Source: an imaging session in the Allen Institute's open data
# Each picture is signalled twice in the visual cortex of a mouse that ran instead of licking

By its score, this mouse had stopped working. It was trained to lick when a flashing picture changed, and it licked in time for 5 of 326 changes. It spent the hour running, and covered about 1.1 km. Yet it often braked when the picture changed, and the upper layers of its primary visual cortex identified almost every flash correctly.

They did so twice. One small group of neurons responded as each picture appeared. A second group, nearly as large and just as strongly driven overall, waited until the picture had gone. The two groups were mixed together in the tissue but behaved differently. The first responded more strongly when the picture had just changed. The second mostly did not, and it seemed to depend more on the animal being in motion.

## The circuit and the experiment

Excitatory neurons in layer 2/3 of primary visual cortex receive visual input from layer 4 and the thalamus, excite one another, and project to higher visual areas. Local inhibitory cells keep their firing sparse, and signals related to movement and arousal adjust their gain.

This session, from the Allen Institute's Visual Behavior project, followed 469 of these neurons, 175 µm below the surface, in a 135-day-old male mouse. The cells made GCaMP6s, a protein that brightens with the calcium that enters during firing. Its glow takes about 1.6 seconds to fall to roughly a third, so the response sizes and timings below mostly refer to newly added signal, with the earlier glow discounted. The neuropil, the mesh of axons and dendrites between the cell bodies, gives a separate signal that pools many cells.

One of eight natural pictures flashed for 250 ms every 750 ms. After ten or more flashes it changed to another, and a lick within 750 ms earned water. There were 201 omitted flashes. The pictures were not those used in training, but the mouse had met them in three earlier sessions. Five minutes of grey screen came before and after the task, and ten showings of a 30-second film ended the session. The mouse ran during 91% of flashes, at a median speed of 30 cm/s overall. All measurements below come from this one animal on this one day.

## A few cells identify each picture

Only 163 cells (35%) were clearly picture-driven, meaning that their best picture raised their brightness at least 5% above their level for a typical picture. Of these, 126 passed that mark for just one of the eight. Each picture drove between 16 and 39 cells, or 3–8% of the population. Most other cells showed smaller preferences, which cannot safely be separated from the glow of their surroundings.

These small groups were dependable. The population identified the picture on 99% of held-out flashes, where chance is 12.5%. After a change it reached 95% within about 150 ms. Eight well-chosen cells, one per picture, gave 96%. The patterns of the first ten minutes still identified 99% of flashes in the last ten.

Sparse but reliable coding of natural scenes is well established (Yoshida and Ohki, 2020). It probably arises because inhibition lets a cell fire only when the scene closely fits its inputs. Here it also means that the mouse's low score did not come from a poor early representation of the pictures.

## A second group responds when the picture disappears

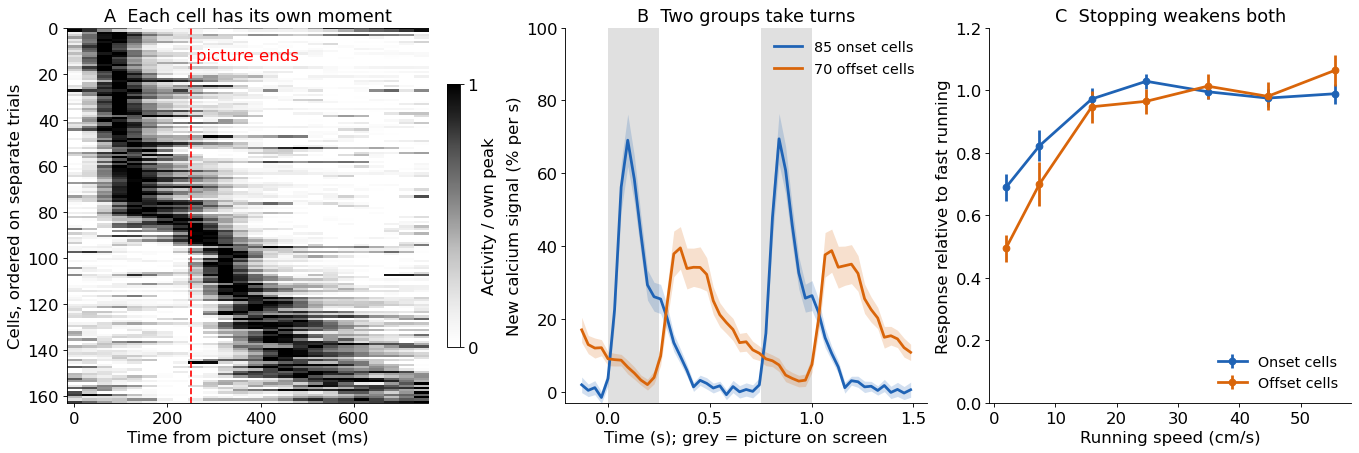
The picture-driven cells fell into two groups by the timing of their response to their best picture (panels A and B). Eighty-five onset cells peaked within 200 ms, typically about 100 ms after the picture appeared. Seventy offset cells, 43% of the driven population, peaked when the screen was grey again. Their median peak came at 420 ms, with the middle half spread between 320 and 480 ms. Their average response was lower but longer, and added up to the same total. Only eight cells fell between the groups.

For a given picture, timing was stable: 90% of cells peaked at the same moment, to within 65 ms, in separate halves of the trials. The groups were not fixed cell types, however. Of 35 cells with a reliably timed response to two pictures, 10 answered the onset of one and the offset of the other.

Every picture had both kinds of response, with 6–21 onset cells and 4–14 offset cells. The late pattern was not a fading copy of the early one. Each pattern reproduced itself across trials with a correlation of almost 0.9. The correlation between the two was only about 0.2, and near zero on a picture's first flash, before any glow had built up. New activity about 200 ms into the grey interval identified the picture 66% of the time. A readout built on the onset pattern managed only 27% at that moment.

The groups were also partly separate in their fluctuations from flash to flash. Cells sharing a picture and a timing had an average correlation of about 0.02. Cells sharing only the picture had about 0.01, and cells preferring different pictures had almost none. All of these are weak, but their order fits shared input within each group.

Offset cells were not keeping time with the rhythm. They responded after the very first flash of a picture and gave no second peak when a flash was omitted. The simplest explanation is that the return to grey is itself a stimulus. Every bright patch darkens and every dark patch brightens, so the retina reports something like the picture's negative, which suits a different set of cortical cells. This would also explain how one cell can take either role. The long spread of peaks could reflect rebound from inhibition or activity passing through local connections. Recurrent connections account well for offset responses in auditory cortex (Bondanelli and colleagues, 2021). Because the flash length never varied, this session cannot prove that the cells follow the picture's end rather than a long delay from its start.

## Stopping weakens the late response most

When the mouse was nearly still, below 5 cm/s, onset cells gave 69% of their running response (95% interval 60–77%). Offset cells gave 49% (43–57%). These figures leave out one minute-long stop full of licking, when both responses were weaker still. Both groups reached full strength at about 15 cm/s and gained little from there to 55 cm/s (panel C above). What mattered was whether the mouse was moving, and hardly how fast. Even at a standstill the population identified 88% of flashes.

Stops were scarce and often came with licking or small shifts of the brain. On the 85 slow flashes free of both, the median onset and offset cells gave 62% and 44%. The weakening therefore holds, but the difference between the groups was less statistically secure. Slow drift over the hour was smaller. Onset responses fell by about 14% and offset responses rose by about 19%, while the pupil's area grew by 30%, perhaps with rising arousal.

Locomotion is known to raise visual gain and to shift responses in this area from transient to sustained (Horrocks and colleagues, 2024). A plausible guess is that offset responses sit nearer the firing threshold and need the extra excitation that running supplies. If so, this mouse's constant running may be why its second group was so prominent.

## A new picture brings a burst, and the next flash a dip

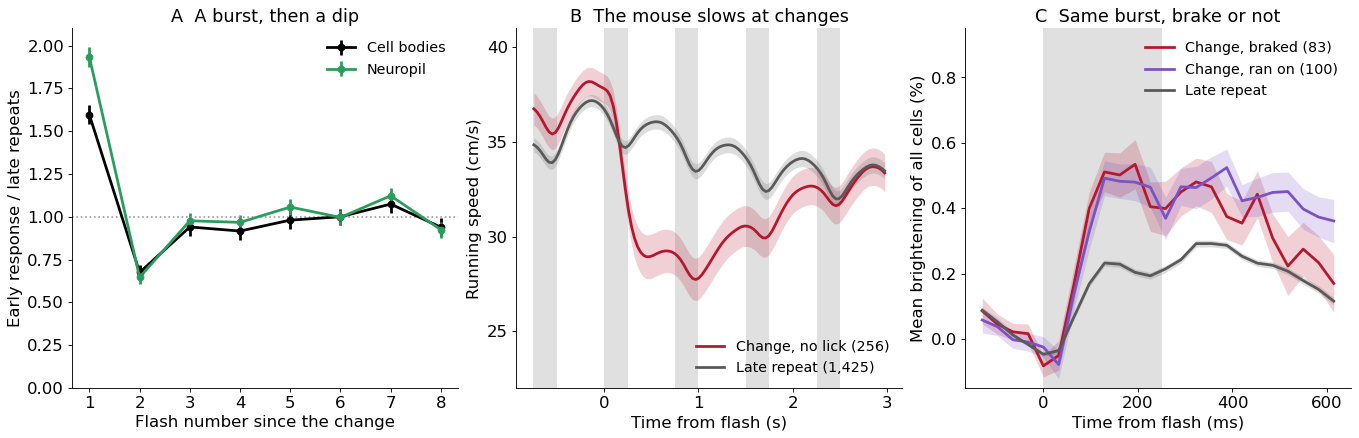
In the first 200 ms of a changed picture, the cell bodies responded 1.6 times as strongly as they did to late repeats, meaning the sixth flash onwards. The neuropil responded 1.9 times as strongly (panel A), and showed this burst for all eight pictures. It was brief: over the whole 750 ms cycle, the excess in the cell bodies was only about 10%.

Among the driven cells, the burst belonged to the onset response. The median onset cell responded 1.39 times as strongly to the first flash of its picture as to late repeats. For the median offset cell the ratio was 0.97. If the indicator fades in one second, these ratios fall to about 1.15 and 0.8, but the gap between the groups persists. The burst also reached cells outside the picture's usual group. On average 1.4 of these produced a large early transient at a change, against 0.8 at a repeat. Over half of the cell bodies' total excess was spread across cells that no picture clearly drove, and some of that may be stray light from the neuropil.

Responses did not then decline smoothly. The second flash evoked only 0.67 of the late-repeat response, and the third was already back at 0.94. This dip lay mostly in the neuropil and the weakly driven cells. The median onset cell still gave about 0.9 of its usual response to its own picture. Running speed, pupil size, eye position and brain movement explained little of the burst or the dip. With these allowed for, the first flash remained 46% above the repeats and the second 27% below. Many cells grew steadily brighter over the first several repeats, probably because the slow indicator accumulates, although some may truly have fired more.

Rest restored the response. One omitted flash raised the next early response to 1.27 times normal. The neuropil also hinted at a much longer memory. The longer a picture had been absent, over gaps from 8 seconds to 6 minutes, the larger its burst, with a correlation of 0.23. The cell bodies showed no dependable trend. The identity of the picture being replaced made no detectable difference to the neuropil's burst.

Synapses that weaken with use and recover with rest can produce such a change signal, and have been proposed as the memory behind this task (Hu and colleagues, 2021). Simple depletion predicts a fall to a plateau, however, and not an undershoot followed by recovery. The dip suggests a second process. One guess is that the burst recruits inhibition lasting about a second. Another is that it briefly exhausts inputs shared by many cells.

## The burst comes whether or not the mouse brakes

On 256 changes the mouse was running briskly and no lick was registered. Its average speed nevertheless fell from 38 to 29 cm/s, beginning about 200 ms after the new picture appeared (panel B above). Ordinary flashes brought a dip of only about 3 cm/s. It braked hard, by more than 15 cm/s, on 32% of these changes, on 21% of omitted flashes and on 10% of comparable repeats. It still braked on 36% of changes in the final quarter of an hour. Some pictures were more effective than others, with braking rates from 12% to 52%.

The cortical burst came before the slowing, but its size said little about whether slowing would follow (panel C). It was 1.60 times the repeat response when the mouse braked and 1.51 times when it ran on with little or no slowing, a difference well within chance. The second-flash dip also appeared when it ran on. When the mouse braked at an ordinary repeat there was no burst at all, with a ratio of 0.98. With picture and prior speed allowed for, the correlation between burst size and braking was only about 0.1 in the cell bodies, which was not significant.

The burst therefore tracked the change far more closely than the action that followed, although a modest link could have been missed. One guess is that the choice to act was made downstream, or in cells outside this small field.

The braking may have been the start of an attempt to lick. It came with a brain shift of about 2.4 µm, against 0.5 µm for braking at repeats, and a similar shift preceded isolated licks. The shift began about 130 ms after the change, but the burst also appeared on changes without one. Licks clustered just after the deadline, following 11% of unrewarded changes, compared with 6% of repeats. The mouse may have been responding too slowly, or failing to reach the spout. Either way, a scored miss here cannot be read as a change that went unseen.

## Eleven cells ramp up between pictures

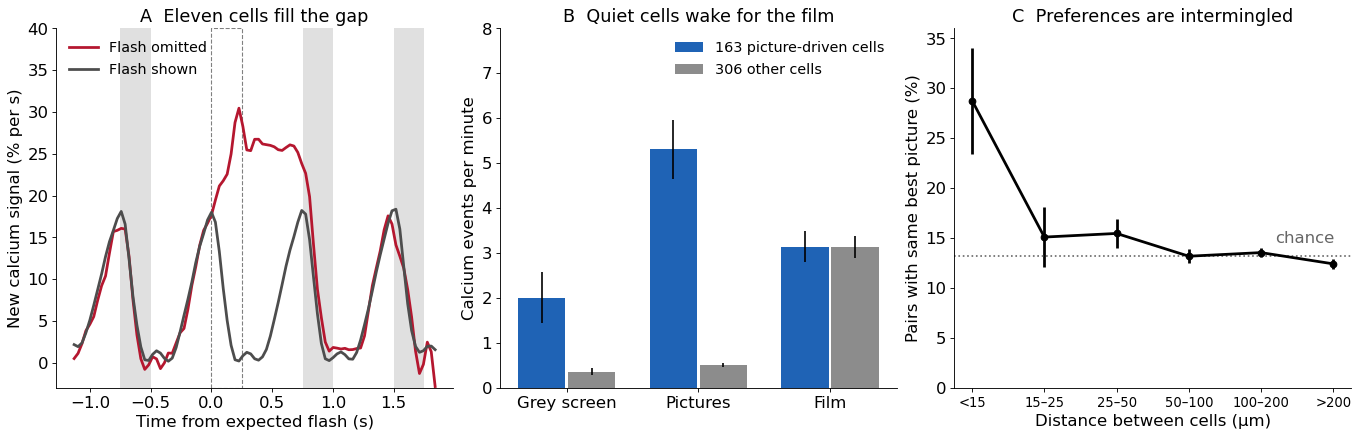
Most of the circuit simply went quiet when a flash was omitted. Most onset cells produced essentially nothing at the moment their picture was due. Eleven cells (2%) clearly did the opposite, with a median activity 3.8 times that during a normal flash. They did so even when the mouse kept a steady pace.

The eleven might be taken for detectors of a broken expectation, but their timing argues against it (panel A). As a group they began to ramp about 300 ms before every flash, and each picture cut the ramp short. When no picture came, the ramp continued and then levelled off until the next flash ended it. Five of the cells merely returned to about the rate they held during minutes of grey screen. The other six exceeded that rate by 2.5 to 5.7 times.

Release from picture-driven inhibition would explain the first five, and an added rebound would explain the rest, although a learned sense of timing is not excluded. Electrical recordings in this task likewise found that visual cortical firing ramps through an omission without interruption (Nitzan and Buzsáki, 2025). Similar ramps are prominent in one class of inhibitory neuron, the VIP cells, when pictures are familiar (Garrett and colleagues, 2020). Here a small minority of excitatory cells followed the same pattern.

## Quiet cells respond to other scenes

The 306 cells that no picture clearly drove were nearly silent for the whole hour. They averaged 0.5 detectable calcium events per minute, close to their 0.4 on a grey screen, while picture-driven cells averaged 5.3. During the film the distinction vanished, and both sets averaged about 3.1 (panel B above). A third of the quiet cells' film events fell within 12 seconds of surges that lit the whole field, neuropil included. Outside these surges, both sets averaged 2.2.

The film came last, when the mouse stopped and started more often, but its effect was more than general excitement. Among the quiet cells, 43% responded repeatably at a particular moment of the film, as did 44% of the picture-driven cells. The strength of a cell's picture response said nothing about its film response, with a correlation of −0.01. This patch of cortex thus showed no sign of a fixed set of visually responsive cells surrounded by unresponsive ones. The likeliest explanation is narrow tuning, such that eight still pictures miss what most cells prefer, including motion.

That left 175 cells (37%) with no clear excitatory preference for either the pictures or the film. They were alive: 98% produced at least one large transient during the session. A wider range of scenes would probably recruit many of them. Cells that never fired are likely to have gone undetected, so the true quiet fraction may be larger.

## Neighbours share little

Two picture-driven cells had a 13% chance of preferring the same picture if paired at random. Pairs 15–50 µm apart did so 15% of the time, and more distant pairs were at chance (panel C above). Only cells that touched or nearly touched, less than 15 µm apart, were clearly more alike, at 29%. Shared fluctuations fell off just as steeply, from a correlation of about 0.1 for the closest pairs to 0.01 or less beyond 25 µm. Light leaking between adjacent cells could produce both effects, so they are weak evidence for tiny clusters. Onset and offset cells were similarly intermingled.

This matches the known fine-scale mixing of preferences in mouse visual cortex, where cells are thought to connect by shared tuning more than by proximity. A downstream neuron sampling this patch would have to choose its inputs cell by cell. From the onset responses it could learn which picture had appeared, with a hint of whether it had just changed. From the offset responses it could learn, a few hundred milliseconds later, which picture had just gone.

